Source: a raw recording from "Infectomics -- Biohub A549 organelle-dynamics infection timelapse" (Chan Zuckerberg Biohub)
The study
The archive films live A549 human lung adenocarcinoma cells carrying fluorescent reporters, uninfected or exposed to a flavivirus, on a combined label-free and light-sheet microscope. With this marker there are 45 dengue fields (five wells) and 9 uninfected fields (one well).

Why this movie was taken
It is one field of many, from well B1, dengue virus at MOI 5; it was not chosen for what it shows and may be uneventful. Left panel: fluorescence, green = G3BP1 (cytosolic; gathers in stress granules), magenta = pAL40 (viral infection reporter). The record does not explain how pAL40 works; in general, sensors of this kind are anchored in the endoplasmic reticulum and move into the nucleus once cut by the viral protease. Right panel: label-free phase of the same field, one plane. 67 frames, 30 min apart, 5 to 38 h after infection (taking the archive's 'hours post perturbation' as the first frame); 0.227 µm per pixel. Fluorescence is a projection that may not span the cells' whole depth, shown at fixed contrast with gamma 0.7; bright parts can saturate. Bleaching, drift and focus are uncorrected. Fields of one well can overlap.

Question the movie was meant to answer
Do the distributions of G3BP1 and the infection reporter, and the cells' shape, change over time after dengue virus is added, and if so when and in which cells?

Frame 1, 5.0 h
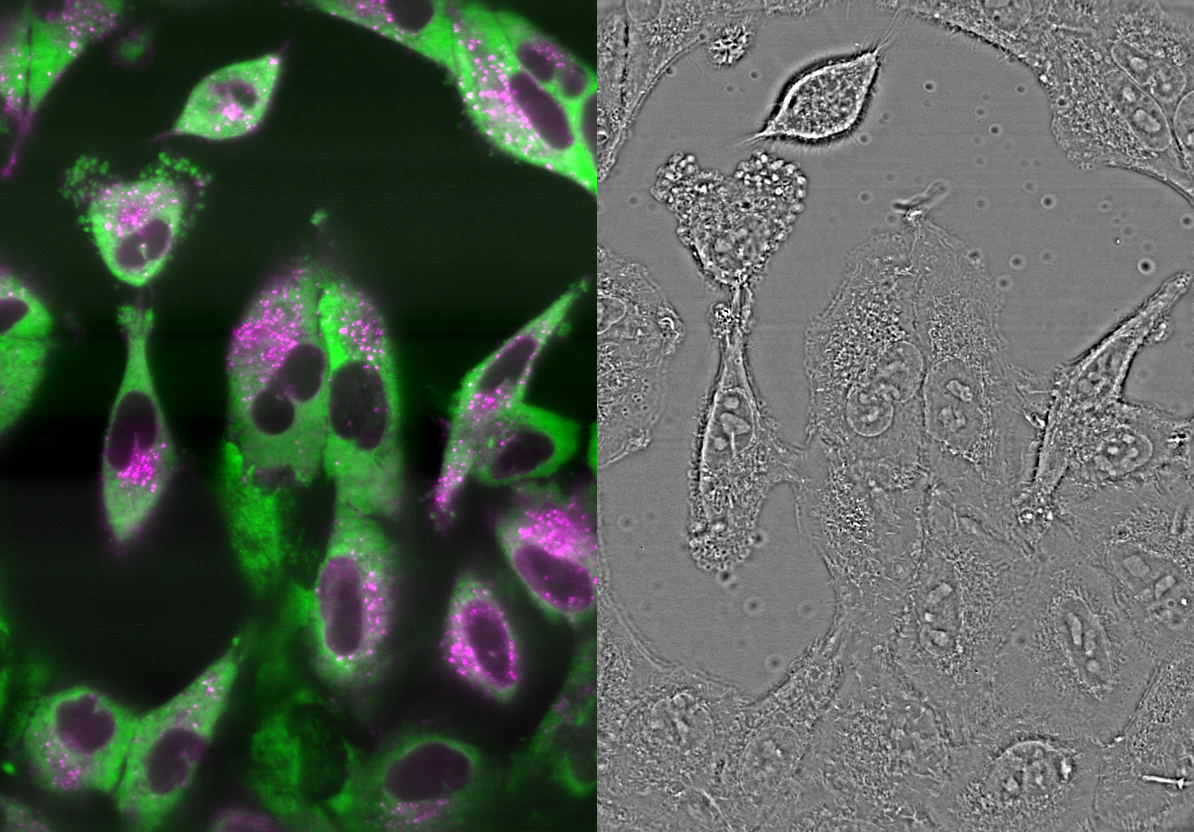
These A549 lung epithelial cells carry two readouts of a dengue infection that is probably still at entry and early translation at 5 h. Dengue's positive-strand RNA is translated at the endoplasmic reticulum into a polyprotein, which the viral NS2B-NS3 protease helps cut; if pAL40 works like related sensors, that protease would release it into the nucleus. G3BP1 is a cytosolic RNA-binding protein that condenses with stalled mRNAs into stress granules when translation initiation is blocked. Other work shows that flaviviruses often suppress these granules, so G3BP1 could stay dispersed even in infected cells.

For now, G3BP1 is smooth through the cytoplasm and excluded from nuclei, with no convincing stress granules. pAL40 sits mainly in cytoplasmic puncta, often clustered beside the nucleus, which may be reporter held in vesicles or aggregates rather than a plain ER network. Nuclei are mostly dim, but a few in the lower cells carry a faint haze; without earlier frames, this is a baseline, not evidence of cleavage.

Most cells are spread in epithelial sheets with clear nucleoli around open gaps. One isolated cell is already blebbing, its G3BP1-filled beads being membrane protrusions rather than stress granules; this early, stress unrelated to viral replication is plausible.

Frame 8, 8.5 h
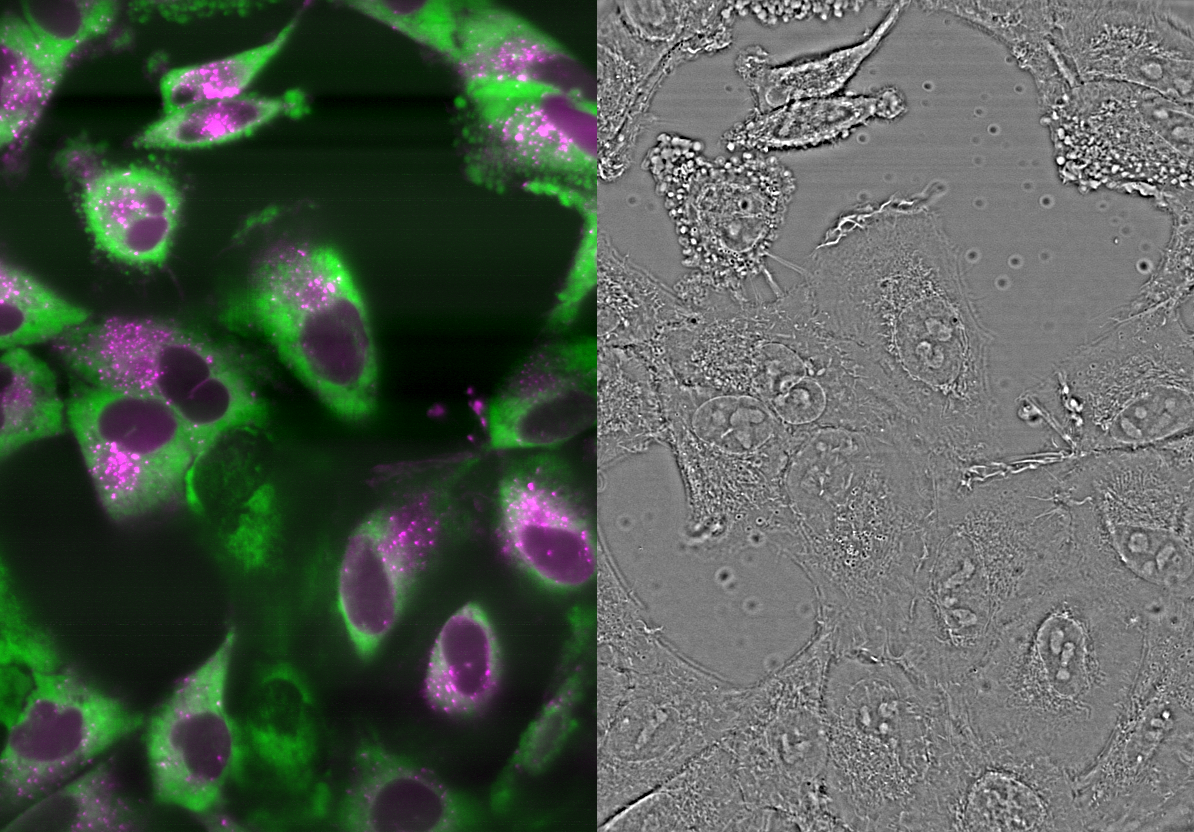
These cells are still dividing, migrating and remodelling their contacts, so any dengue replication under way has not visibly stopped normal physiology. The spindle-shaped cell in the gap rounded up by 5.5 h, split into two daughters by 6.0 h, and both had re-elongated by 7.0 h. The binucleate cell parted from its neighbour and joined the once-isolated elongated cell, while that neighbour crept into the open space.

G3BP1 stays smooth in the cytoplasm, so translation is probably not broadly arrested, though viral suppression of granules would look the same. pAL40 remains mostly in perinuclear puncta. Several nuclei, including that of the cell entering the gap, look modestly hazier; this could be early cleavage, but reporter build-up or focus could also explain it.

The blebbing cell remains attached, and the daughters and a cell at the sheet edge bleb too, so the earlier stress reading weakens in favour of membrane activity linked to motility or respreading.

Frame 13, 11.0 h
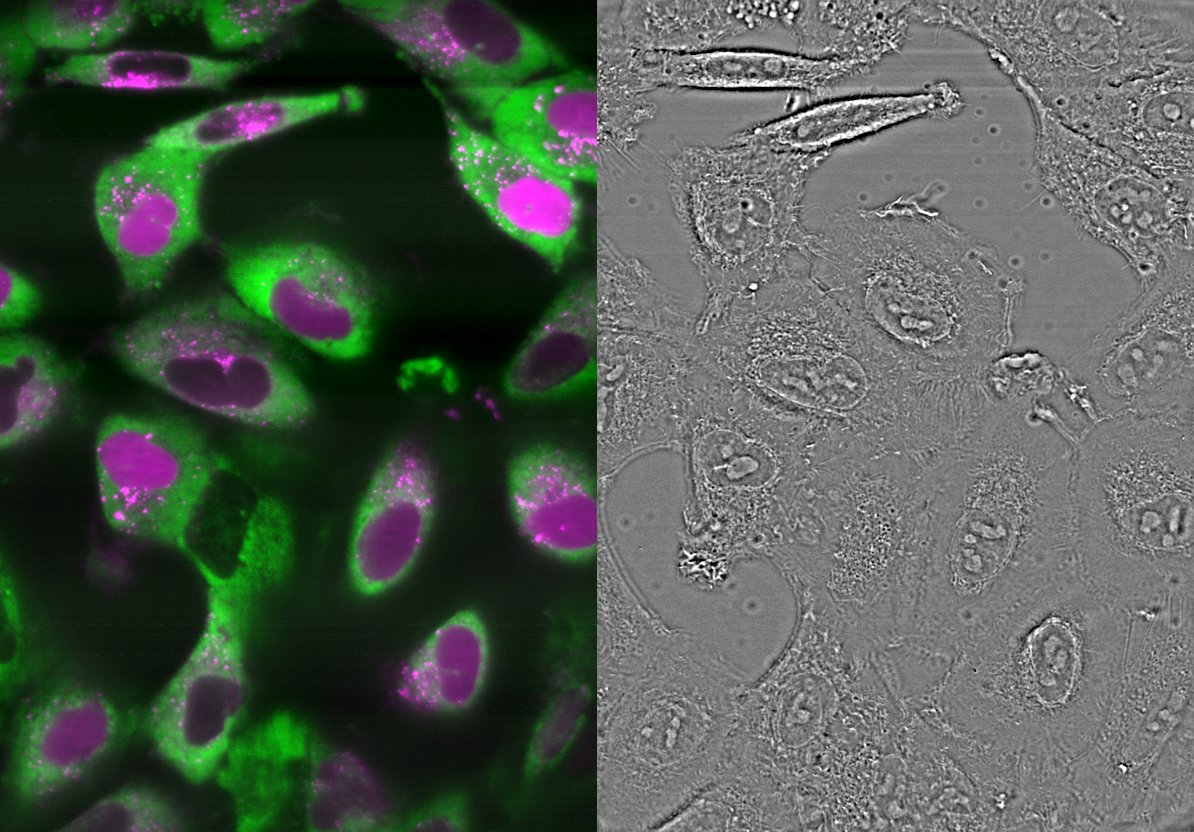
Viral protease activity is probably now becoming detectable, as pAL40 moves into the nuclei of several separate cells. In the cell bordering the lower-left gap, nuclear signal climbs from 9.0 h, is clearly brighter by 9.5 h and nearly doubles again to a near-plateau by 10.5-11 h, while its cytoplasmic puncta thin. The blebbing cell above it fills its nucleus over the same hours, and the cell in the open gap follows more slowly. Another cell, entering from the right, already had a bright nucleus by 9.5 h, so its onset was missed. A similar ER-anchored reporter begins to enter nuclei about 8 h after dengue infection (PMC9640912). The adjacent cell with a cleft nucleus stays dark, which argues against a field-wide focus change and fits staggered infection, although reporter build-up remains possible.

G3BP1 stays dispersed even in cells with bright nuclei, consistent either with viral suppression of stress granules or with no translational arrest.

Normal behaviour continues: a cell at the lower edge rounded up by 9.0 h, formed two daughters by 9.5 h and these then respread. The blebbing cell smoothed and spread by 10.5 h even as its nucleus filled, supporting reversible membrane activity. The apparent paired nuclei in the cleft-nucleus cell now look like one folded nucleus, so "binucleate" was probably wrong.

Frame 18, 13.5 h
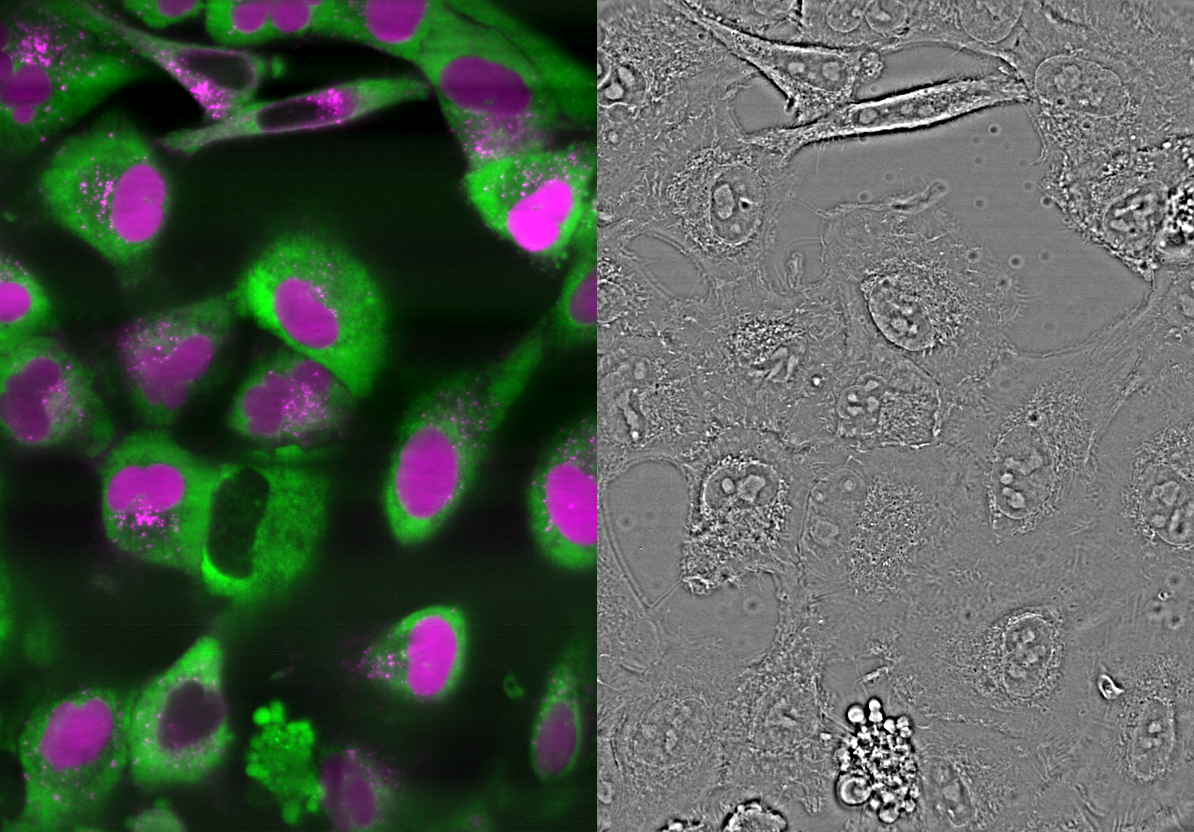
Viral protease activity is probably spreading cell by cell: nuclear pAL40 rises steadily in the elongated cell right of centre and in the compact cell below it. The two spindle cells bordering the upper gap keep dark nuclei beside reporter puncta. The G3BP1-rich cell with the darkest nucleus shows almost no pAL40, so it may lack reporter rather than virus.

The cleft-nucleus cell lost its nuclear boundary by 11.5 h and its puncta scattered, as expected in mitosis. Two daughters were present by 12.0 h and their nuclei had re-formed by 12.5 h. Both are hazier than the mother's; new cleavage is possible, but reporter could also have been captured as the nuclear envelopes re-formed.

Two cells collapse, probably by apoptosis. A right-edge cell with moderate nuclear pAL40 is still flat at 11.5 h, but by 12.0 h only a tight cluster of G3BP1-filled blebs occupies its place, beside the cell with the brightest nucleus. A lower-edge cell with little pAL40 does the same between 13.0 and 13.5 h. Death at this stage therefore does not follow reporter activation, and infection cannot be assigned as the cause. G3BP1 remains dispersed in the intact cells.

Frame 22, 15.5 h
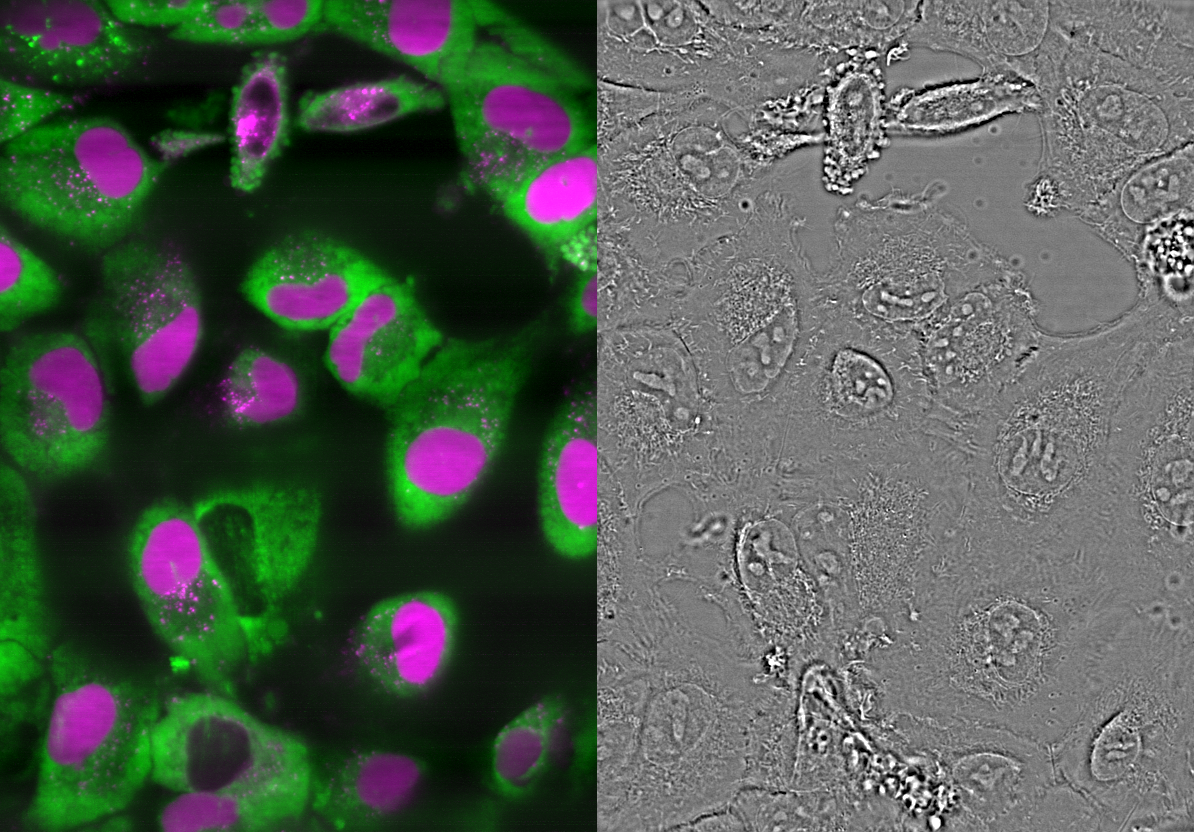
An infected-looking cell has now divided: the cell below the upper gap, with nuclear pAL40, rounds up and forms a metaphase plate by 14.5 h. pAL40 then spreads through its cytoplasm, leaving the chromosomes dark, and re-enters both daughter nuclei by 15.0 h. This pool is therefore probably soluble and import-competent, as expected of cleaved reporter, though uncleaved soluble reporter is not excluded. Nuclear signal also climbs in nearby undivided cells, while the G3BP1-rich cell's nucleus stays dark.

The upper-left corner cell gives the first candidate stress granules: bright G3BP1 foci appear by 15.0 h and multiply by 15.5 h, in cytoplasm that is flat and free of blebs in phase. They could mark translational arrest, viral or otherwise, although a single marker cannot prove granule identity.

One spindle cell rounds, blebs and re-extends at a new angle with its nucleus intact, so this is not mitosis. The lower-edge corpse loses most of its G3BP1 signal by 14.5 h while its refractile remains are drawn out along its neighbours; leakage or displacement from the imaged volume could explain that. The right-edge bleb cluster slides clear of the bright-nucleus cell, and round pAL40 bodies beside it from 14.5 h are probably nuclear fragments, supporting apoptosis there.

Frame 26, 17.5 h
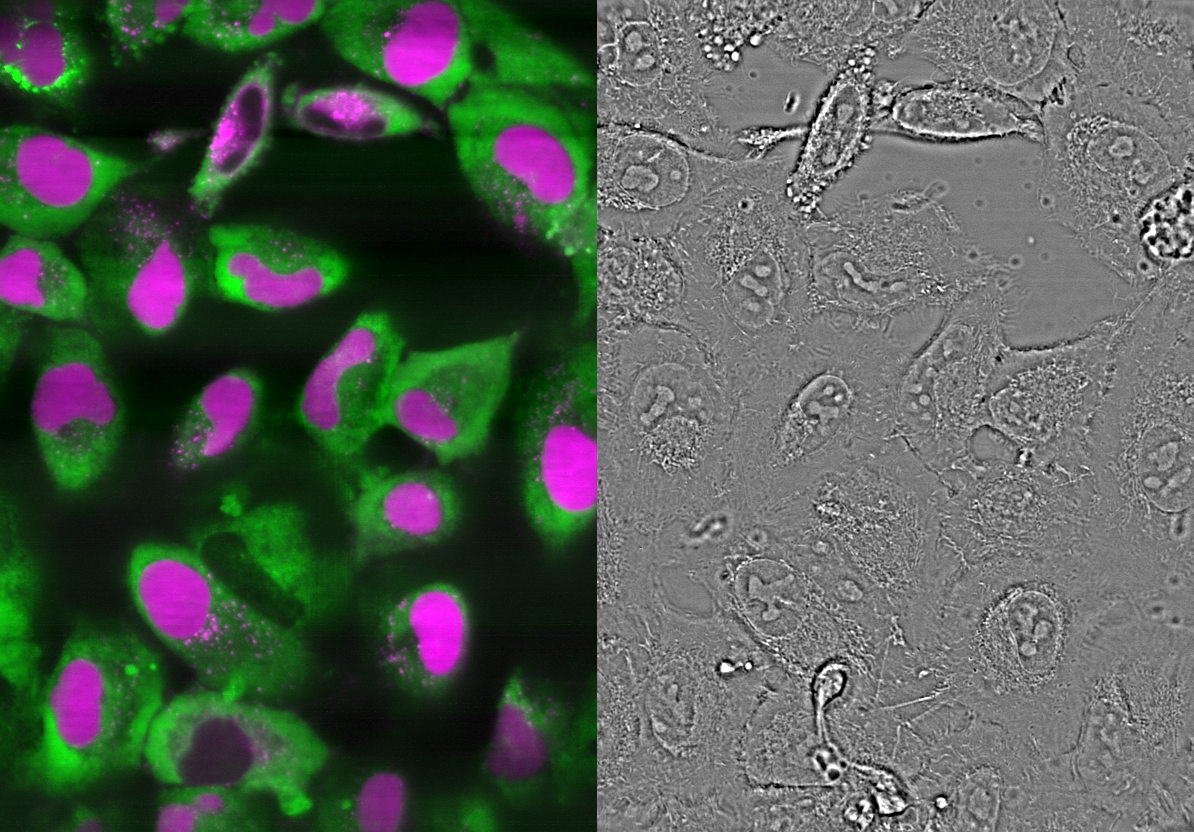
Cells with high nuclear pAL40 are still completing mitosis, so the probable viral protease activity has not blocked the cell cycle here. The elongated cell right of centre keeps an intact bright nucleus at 16.5 h. By 17.0 h it has contracted onto retraction fibres around a metaphase plate, with pAL40 released through its cytoplasm. By 17.5 h two daughters have already regained nuclear pAL40. This repeats the earlier division and supports a soluble, import-competent pool, which daughters can inherit without fresh cleavage. A left-edge cell loses its nuclear contrast at 16.5 h and regains it by 17.5 h, probably another division. The earlier sibling pair separates.

The upper-left cell's G3BP1 foci enlarge into a clump beside the nucleus by 17.0 h and arc around it by 17.5 h, as coalescing stress granules might; the blebs nearby belong to an adjoining cell. Other intact cells keep G3BP1 dispersed, and both spindle cells keep dark nuclei. The right-edge corpse comes free of its neighbours, trailing a round pAL40 body at 16.5 h, probably a nuclear fragment.

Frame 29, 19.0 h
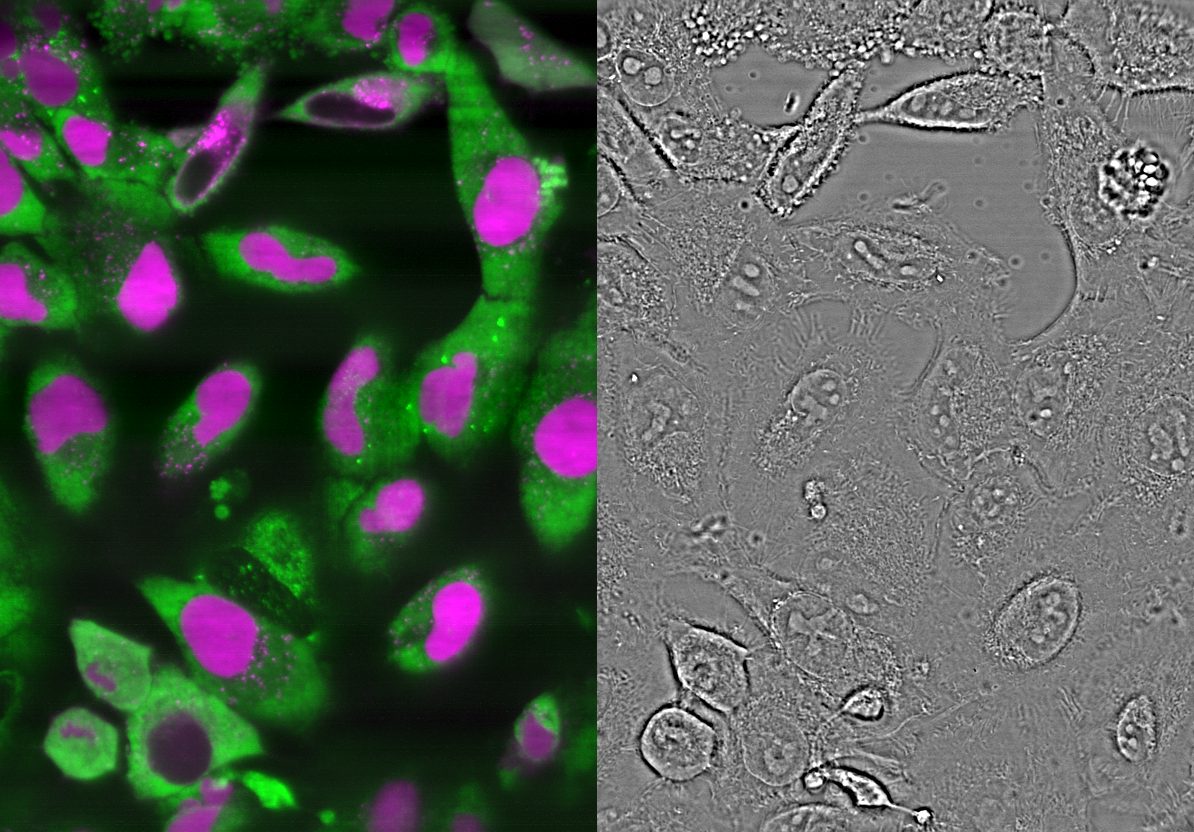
The clearest candidate stress granules so far form in a cell with probable viral protease activity. The cell right of centre extends up the gap margin and contacts the pAL40-bright cell above by 18.5 h. Several compact G3BP1 foci then appear around its nucleus by 19.0 h, while its cytoplasmic G3BP1 remains largely diffuse. Abrupt onset without blebbing fits a local block in translation initiation, perhaps through PKR sensing viral RNA, but one frame cannot prove it. A cell below centre with almost no pAL40 also gains G3BP1 specks, so the response need not track reporter activation. The upper-left cell's foci thin out, suggesting disassembly, although focus could contribute.

Another pAL40-bright cell, at lower left, divides: its reporter disperses by 18.5 h, and two compact daughters have partly regained nuclear signal by 19.0 h. The spindle cells' nuclei stay dark. The G3BP1 beads beside the upper-right cell's nucleus coincide with the blebbing body lying against it, so they are probably not its granules.

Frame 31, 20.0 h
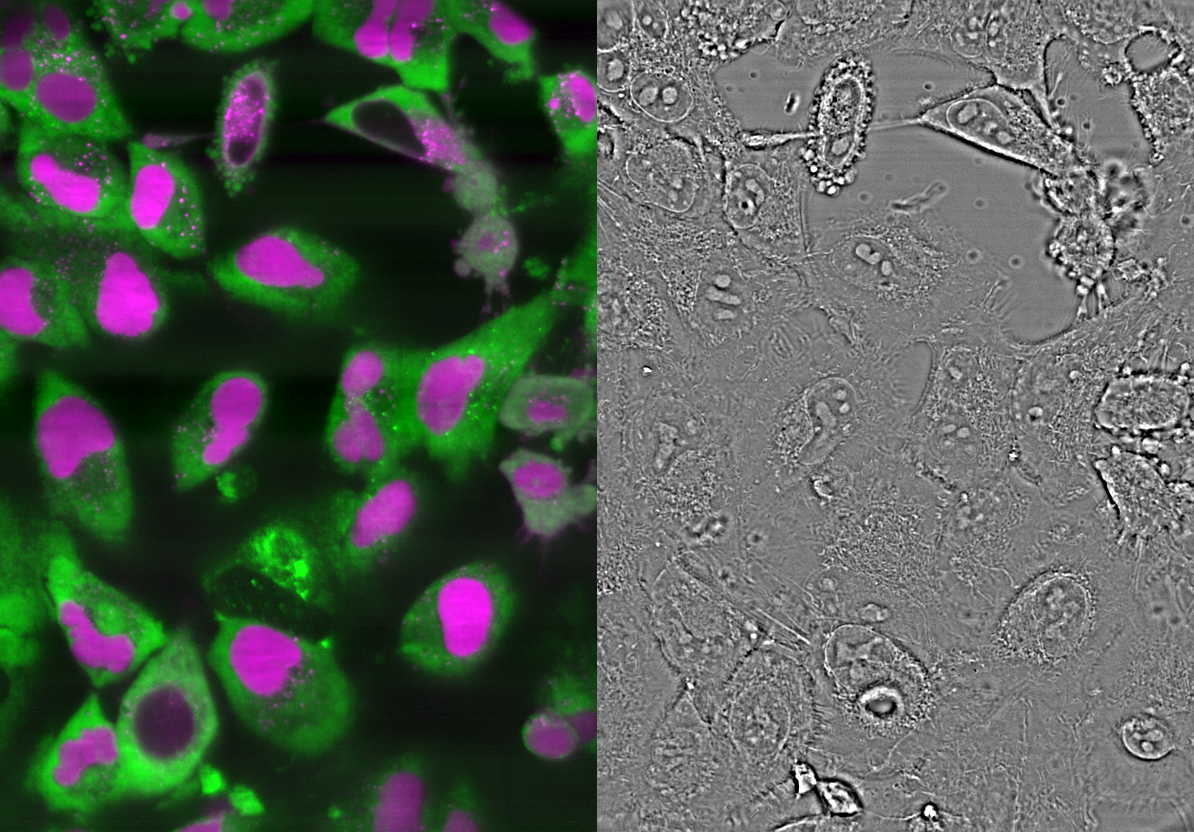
Two more cells with strong nuclear pAL40 appear to divide, so probable protease activity still coexists with an active cell cycle. The right-edge cell goes from an intact bright nucleus at 19.0 h to dark condensed chromosomes in reporter-filled cytoplasm by 19.5 h, then to two daughters regaining nuclear signal by 20.0 h. The upper-right cell leaks pAL40 from a still-outlined nucleus at 19.5 h and becomes two small blebbing bodies by 20.0 h; division is likely, but apoptosis is not excluded. The lower-left daughters have respread with bright, lobed nuclei.

G3BP1 condensation looks dynamic. In the cell right of centre, the compact foci shrink into fine specks within an hour, fitting partial stress-granule disassembly and renewed translation, though focus could contribute. Its left neighbour gains foci by 19.5 h while its nucleus pinches into two lobes, without visible mitotic condensation. Below centre, specks in the pAL40-poor cell enlarge into irregular clumps, perhaps coalescing granules or dying-cell aggregates. Both spindle cells' nuclei stay dark.

